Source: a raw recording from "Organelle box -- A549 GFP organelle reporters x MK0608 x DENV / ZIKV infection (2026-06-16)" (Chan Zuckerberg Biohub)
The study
Live A549 human lung adenocarcinoma cells carrying one GFP organelle marker and one mCherry virus reporter are filmed with or without dengue or Zika virus, and with the antiviral MK-0608 (described as blocking viral genome replication) or DMSO.

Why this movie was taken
It is one of 16 fields of well D2, dengue virus plus 30 µM MK-0608. Companion wells are uninfected with DMSO, uninfected with MK-0608, and dengue with DMSO. Nobody chose this field for what it shows. Top left: GFP-TOMM20 (mitochondrial outer membrane), a maximum projection that may not span the cells' depth. Top right: label-free phase, one plane. Bottom left: mCherry pAL40, a dengue sensor; from general knowledge, such sensors are anchored in the endoplasmic reticulum and enter the nucleus once cut by the viral protease. Bottom right: merge, GFP green, mCherry magenta. Spinning-disk confocal, 0.353 µm per pixel, display gamma 0.7, fixed contrast; bright parts may saturate. Four frames, at 0, 6, 12 and 18 h after the first; filming began a few hours after virus was added, dose not given. Cells can move, divide or detach unseen between frames. No bleaching, drift or focus correction.

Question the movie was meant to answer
In dengue-exposed cells given MK-0608, do the sensor's location, the mitochondria or the cells change over 18 h, and if so how?

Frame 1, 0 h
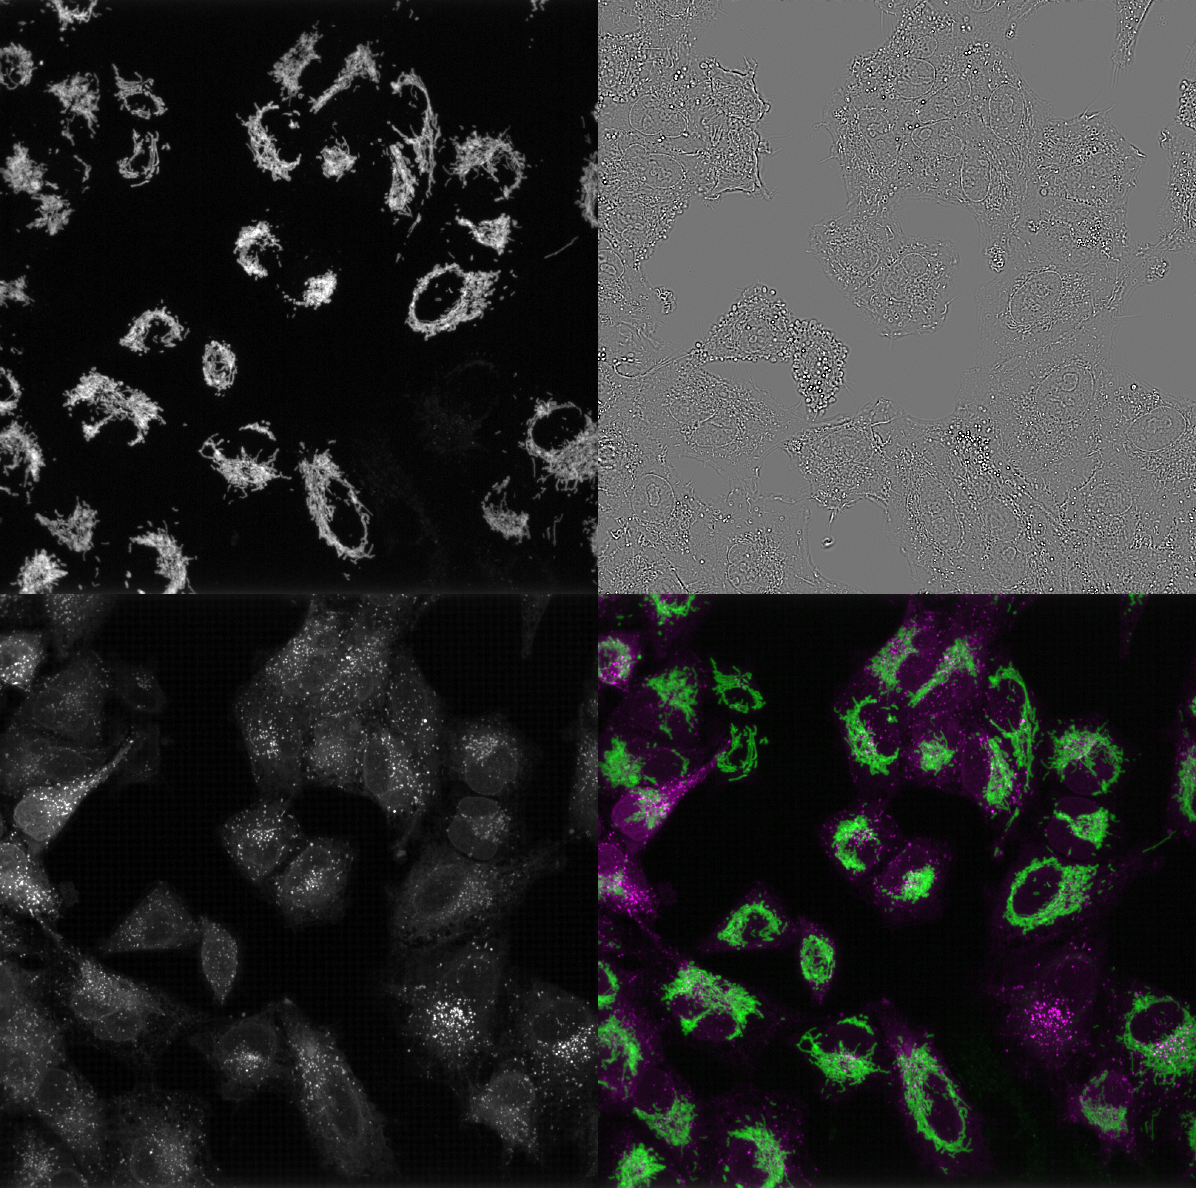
These A549 lung epithelial cells would serve dengue as both host and factory. The virus translates its RNA into a polyprotein at the ER, where the viral protease NS2B-NS3 cuts it, and genomes are copied on remodelled ER membrane. The sensor probably taps that step: while intact it should stay on ER membranes, and once cut, its mCherry should collect in the nucleus, as in a published ER-anchored dengue reporter (PMC9640912). MK-0608, a nucleoside analogue, should starve this process by blocking genome copying, though incoming RNA could still yield a little protease. TOMM20 reports whether the mitochondria, which dengue can remodel, keep their form.

At this point no cell shows clear sensor cleavage. Sensor signal fills the cytoplasm and often outlines the nuclear envelope, which is continuous with the ER, while nuclei are dimmer than or about level with their surroundings. The bright perinuclear puncta are probably sensor in lysosomes or aggregates, rather than cleavage. One bright, elongated cell at the left has a nucleus with a bright rim and a net-like overlay, still only about 0.6 times as bright as its cytoplasm, so it looks like high expression of intact sensor in a thick cell. Mitochondria form tubular networks crowded around or to one side of nuclei, without widespread fragmentation. One cell nearly lacks GFP-TOMM20 yet carries strong sensor puncta, so reporter expression is uneven. The cells are mostly flat and spread in loose islands, a few rimmed or packed with refractile blebs, vesicles or droplets.

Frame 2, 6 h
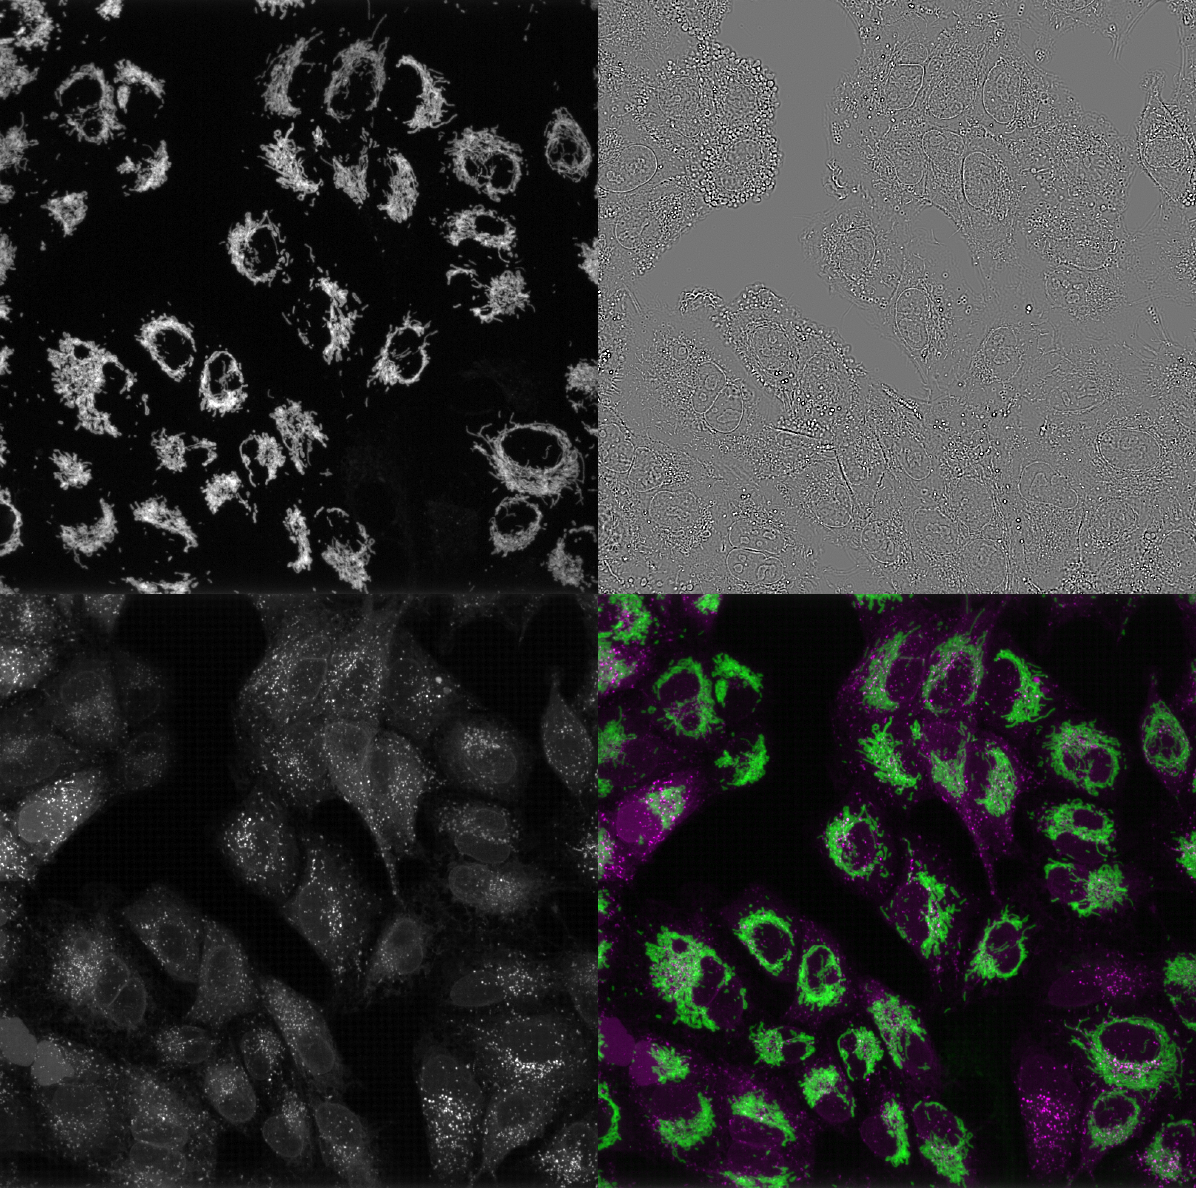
The population is still growing and moving, and most cells show no clear sign of viral protease activity. Smaller cells, several lying close together, now crowd the lower-middle area where a few large ones lay, so division probably contributed, though none was caught and migration could also fill it. In most cells the sensor remains cytoplasmic and punctate, with nuclei dim or about level with their surroundings and many still outlined by envelope signal.

The clearest exception is at the lower left edge, where two adjacent nuclei, with outlines and nucleoli visible in phase, now hold smooth mCherry about three to five times brighter than the nearby cytoplasm. They probably hold cut sensor, perhaps made by protease translated from incoming RNA or from replication that escaped the drug. High expression alone would not favour the nucleus this way, though the cells may have arrived from outside the field. The bright cell above has become less elongated, and its nucleus has changed: the net-like texture has gone, and smooth mCherry now slightly exceeds the cytoplasm, up from well below it. Cleavage has probably begun there too.

Mitochondria keep tubular networks, often encircling nuclei, so neither infection nor MK-0608 has visibly broken them up.

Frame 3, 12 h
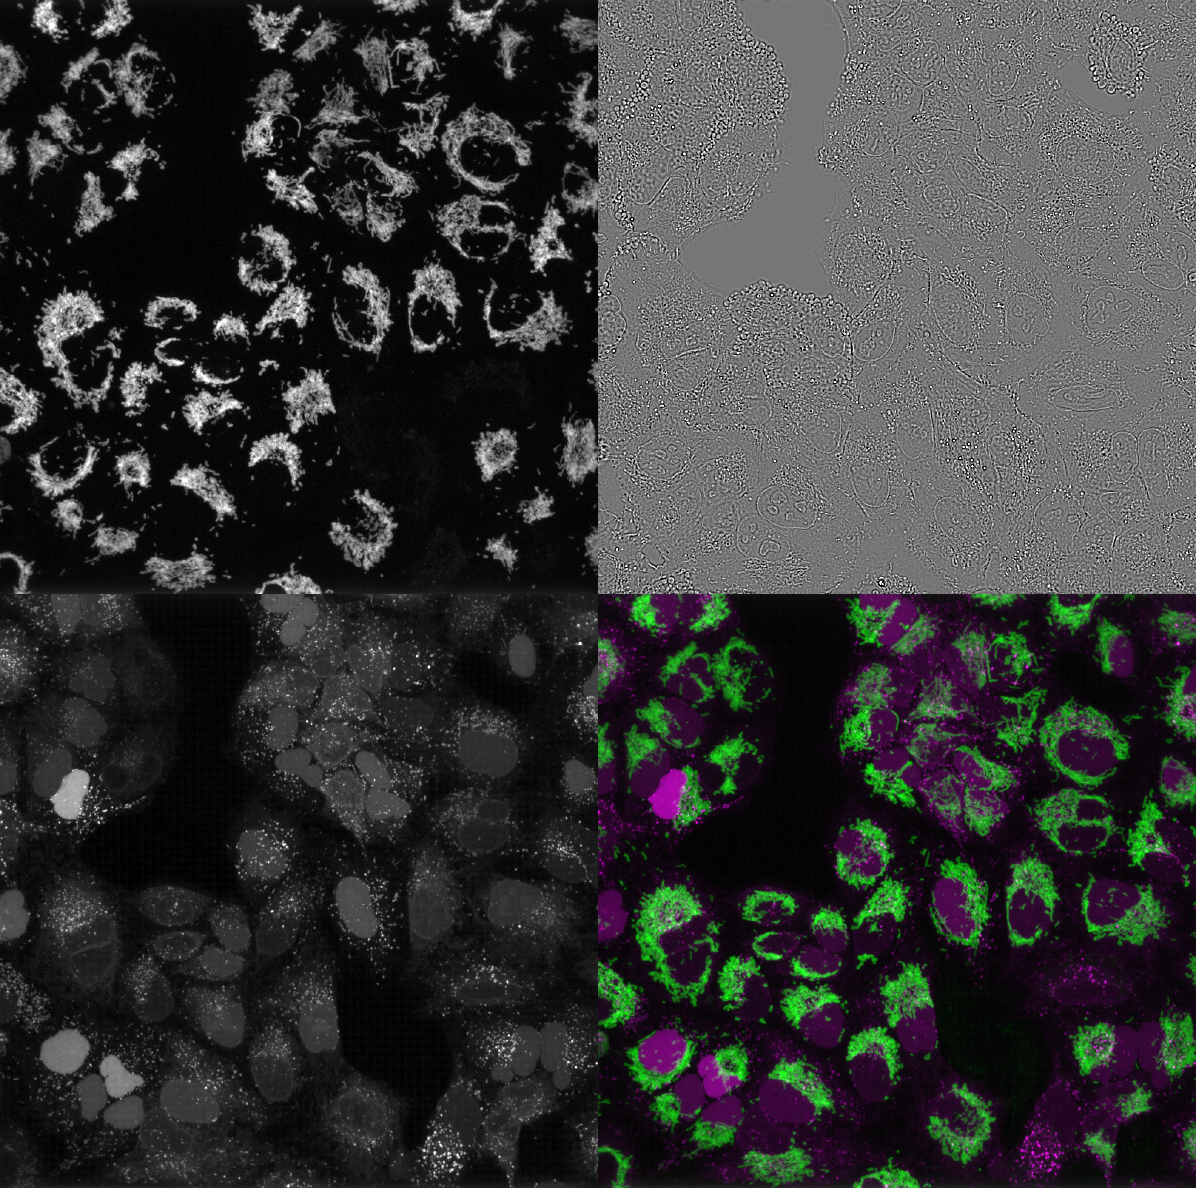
Sensor cleavage has probably spread from a few cells to much of the population, despite MK-0608. About half the nuclei now hold smooth mCherry at least 1.5 times brighter than the surrounding cytoplasm, which fits a fragment cut from the ER and imported. The bright cell at the left has shifted furthest: its nucleus is now about 12 times brighter than a depleted cytoplasm, confirming the small gain at 6 h and arguing against thickness or high expression alone. Two neighbouring nuclei at the lower left, probably the early pair, have more than doubled in brightness, so the fragment keeps accumulating once a cell starts. Nuclear brightness varies, probably with both sensor level and protease activity, and other cells keep dim nuclei with an outlined envelope, so onset is staggered.

Because replication was not measured, the protease could come from accumulated translation of incoming RNA or from replication escaping the drug. A shift from drug, light or crowding alone is unlikely, because uninfected cells filmed the same way, with or without MK-0608, keep the sensor cytoplasmic.

Mitochondria still form perinuclear networks, even around mCherry-filled nuclei; some tubules look shorter and more granular, but some uninfected cells show this too. The cells have packed closer and the open gap has narrowed, with no obvious mass rounding or loss, so sensor relocation is outpacing visible damage.

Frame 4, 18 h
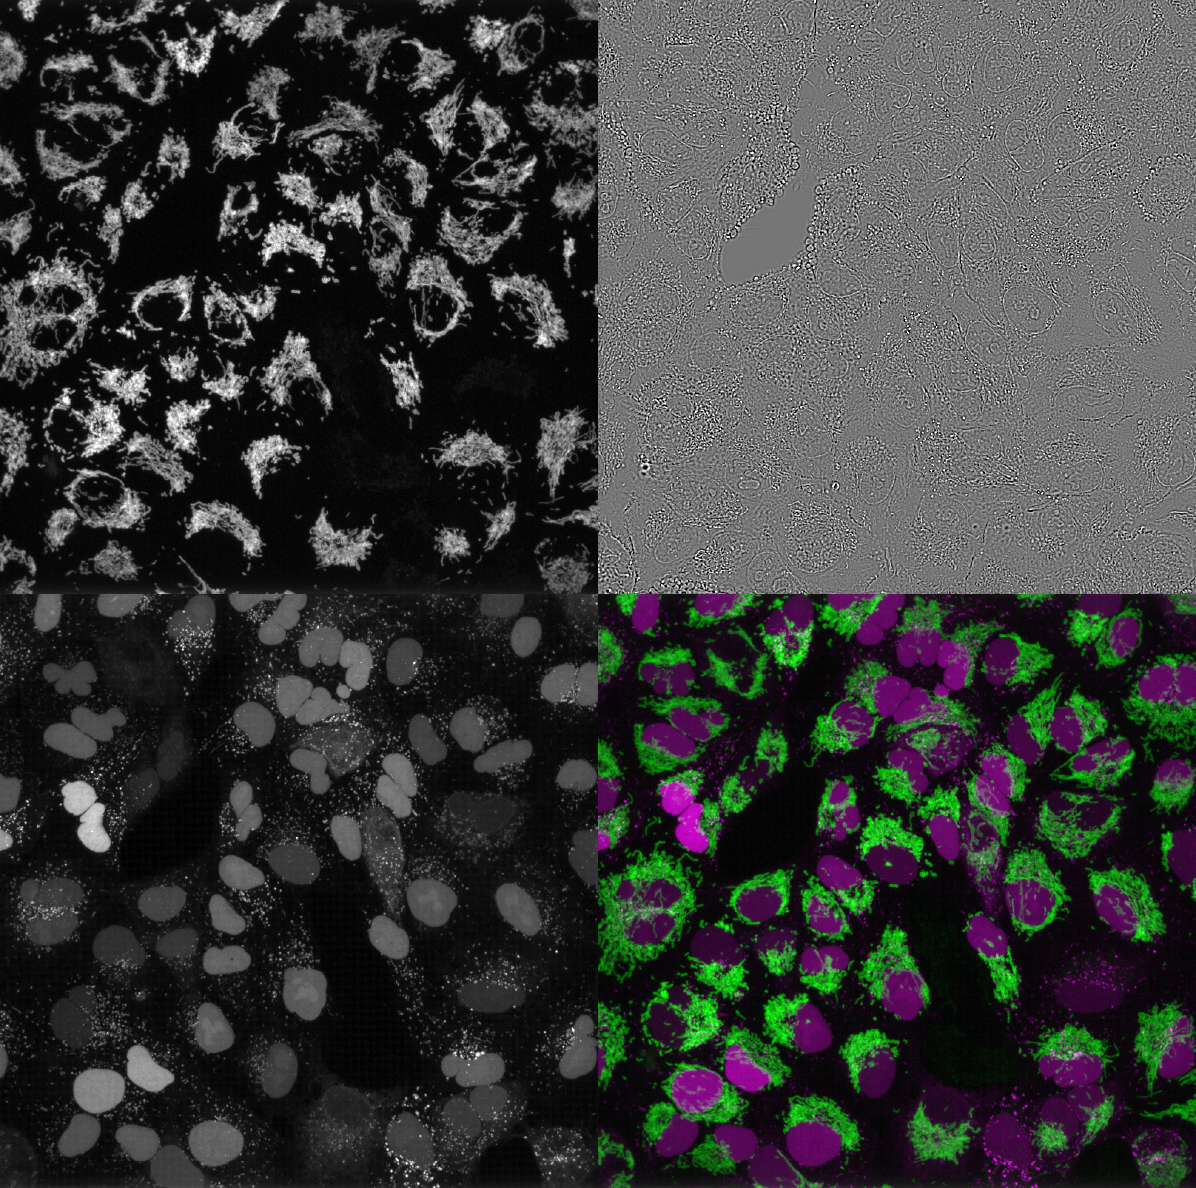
Sensor relocation is now nearly population-wide, so MK-0608 has not kept these cells from what looks like protease cleavage. About nine in ten nuclei, including many dim or level with their surroundings at 12 h, hold mCherry above a cytoplasm whose diffuse signal has fallen by roughly two fifths, as expected if ER-anchored sensor is cut and its fragment imported. A few nuclei also show brighter inner patches, probably fragment held in nucleoli. Cytoplasmic puncta persist, probably a pool the protease cannot reach. A few cells, including a spindle-shaped one right of centre, keep mostly cytoplasmic signal, perhaps with little or no protease.

Cut mCherry can accumulate, so even low protease from incoming RNA might suffice; escaped replication remains possible. A shift unrelated to virus is unlikely, since none of 54 nuclei scored in uninfected fields, with and without MK-0608, reached 1.5 times their cytoplasm at this time. The brightest nucleus at the left is now two abutting bodies, one of them notched, from division or lobing.

Mitochondria remain mostly tubular around mCherry-filled nuclei, some long and thin. A minority of cells hold short, thick or granular ones, as do some uninfected cells, so the change at 12 h has not become general fragmentation. The cells have nearly closed the gap without widespread rounding or loss, so over 18 h the sensor changed far more than mitochondria or cell health.

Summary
Dengue translates its genome at the ER, where the viral protease cuts the polyprotein. The sensor probably sits on the same membrane and sends mCherry into the nucleus once cut. MK-0608 should block genome copying, but not translation of incoming RNA or the protease itself.

At 0 h, the sensor was cytoplasmic and punctate and often outlined the nuclear envelope; none of 23 nuclei scored reached 1.5 times their cytoplasm. At 6 h, most cells were unchanged, but two adjacent nuclei held smooth mCherry and one bright cell's nucleus had just overtaken its cytoplasm. By 12 h, about half of the scored nuclei (26 of 52) passed that mark, and by 18 h about nine in ten (58 of 65), while diffuse cytoplasmic signal roughly halved from its starting level. This loss alongside nuclear gain fits release from the ER better than simple extra expression.

Mitochondria stayed largely tubular and perinuclear, with short or granular ones in a minority of cells, as in uninfected fields. The cells packed closer and nearly closed the open gap, probably through division and migration, without widespread rounding or loss.

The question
Largely answered for this field. The sensor's location clearly changed: it was mainly cytoplasmic at 0 and 6 h, nuclear in about half the cells at 12 h and in most at 18 h. Mitochondria showed no lasting, widespread change across the four frames, and the cells became more crowded while remaining attached.

The relocation depends on exposure to virus. In two uninfected fields, one with DMSO and one with MK-0608, none of 54 nuclei scored at 18 h reached 1.5 times their cytoplasm, so the drug, imaging and crowding do not explain it. A published ER-anchored reporter behaves alike in U2OS cells: it moves to the nucleus from about 8 h after infection and not in mock cells (PMC9640912). Viral protease cleavage is therefore the likeliest cause.

The drug may have delayed it. At 6 h, 27 of 62 nuclei in two dengue fields with DMSO had passed the mark, against 3 of 35 here, yet by 18 h relocation was widespread in both. This is one well each, with uneven cell density, so the delay is suggestive. Genome replication was not measured: incoming RNA could supply enough protease, or replication could have escaped. Six-hour gaps also hide individual onset times.

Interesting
Several nuclei at 18 h are lobed or lie in abutting groups, and one large cell at the left has several nuclear bodies inside one mitochondrial network. Lobed and paired nuclei also occur in uninfected fields, and a cell near that place, probably the same one, already had two nuclei at 0 and 6 h. Ordinary A549 variation is therefore the simplest reading, made easier to see once mCherry fills the nucleus. I am fairly sure of the shapes; counting lobed nuclei with a DNA label across wells would test for any added effect.

A few cells, including the spindle-shaped one, keep cytoplasmic sensor beside nuclear-positive neighbours at 18 h, as a few do in dengue fields without drug. They may be uninfected, late or resistant to infection. I am fairly sure of the difference; single-cell tracking followed by staining for NS3 and viral RNA would separate these options.

An area right of centre, below that cell, is nearly dark for both reporters at 12 and 18 h, yet phase shows nuclei there and faint GFP-TOMM20 remains. It contains reporter-poor cells, whose infection the sensor would miss. I am confident of this; viral antigen staining would show whether they are infected.

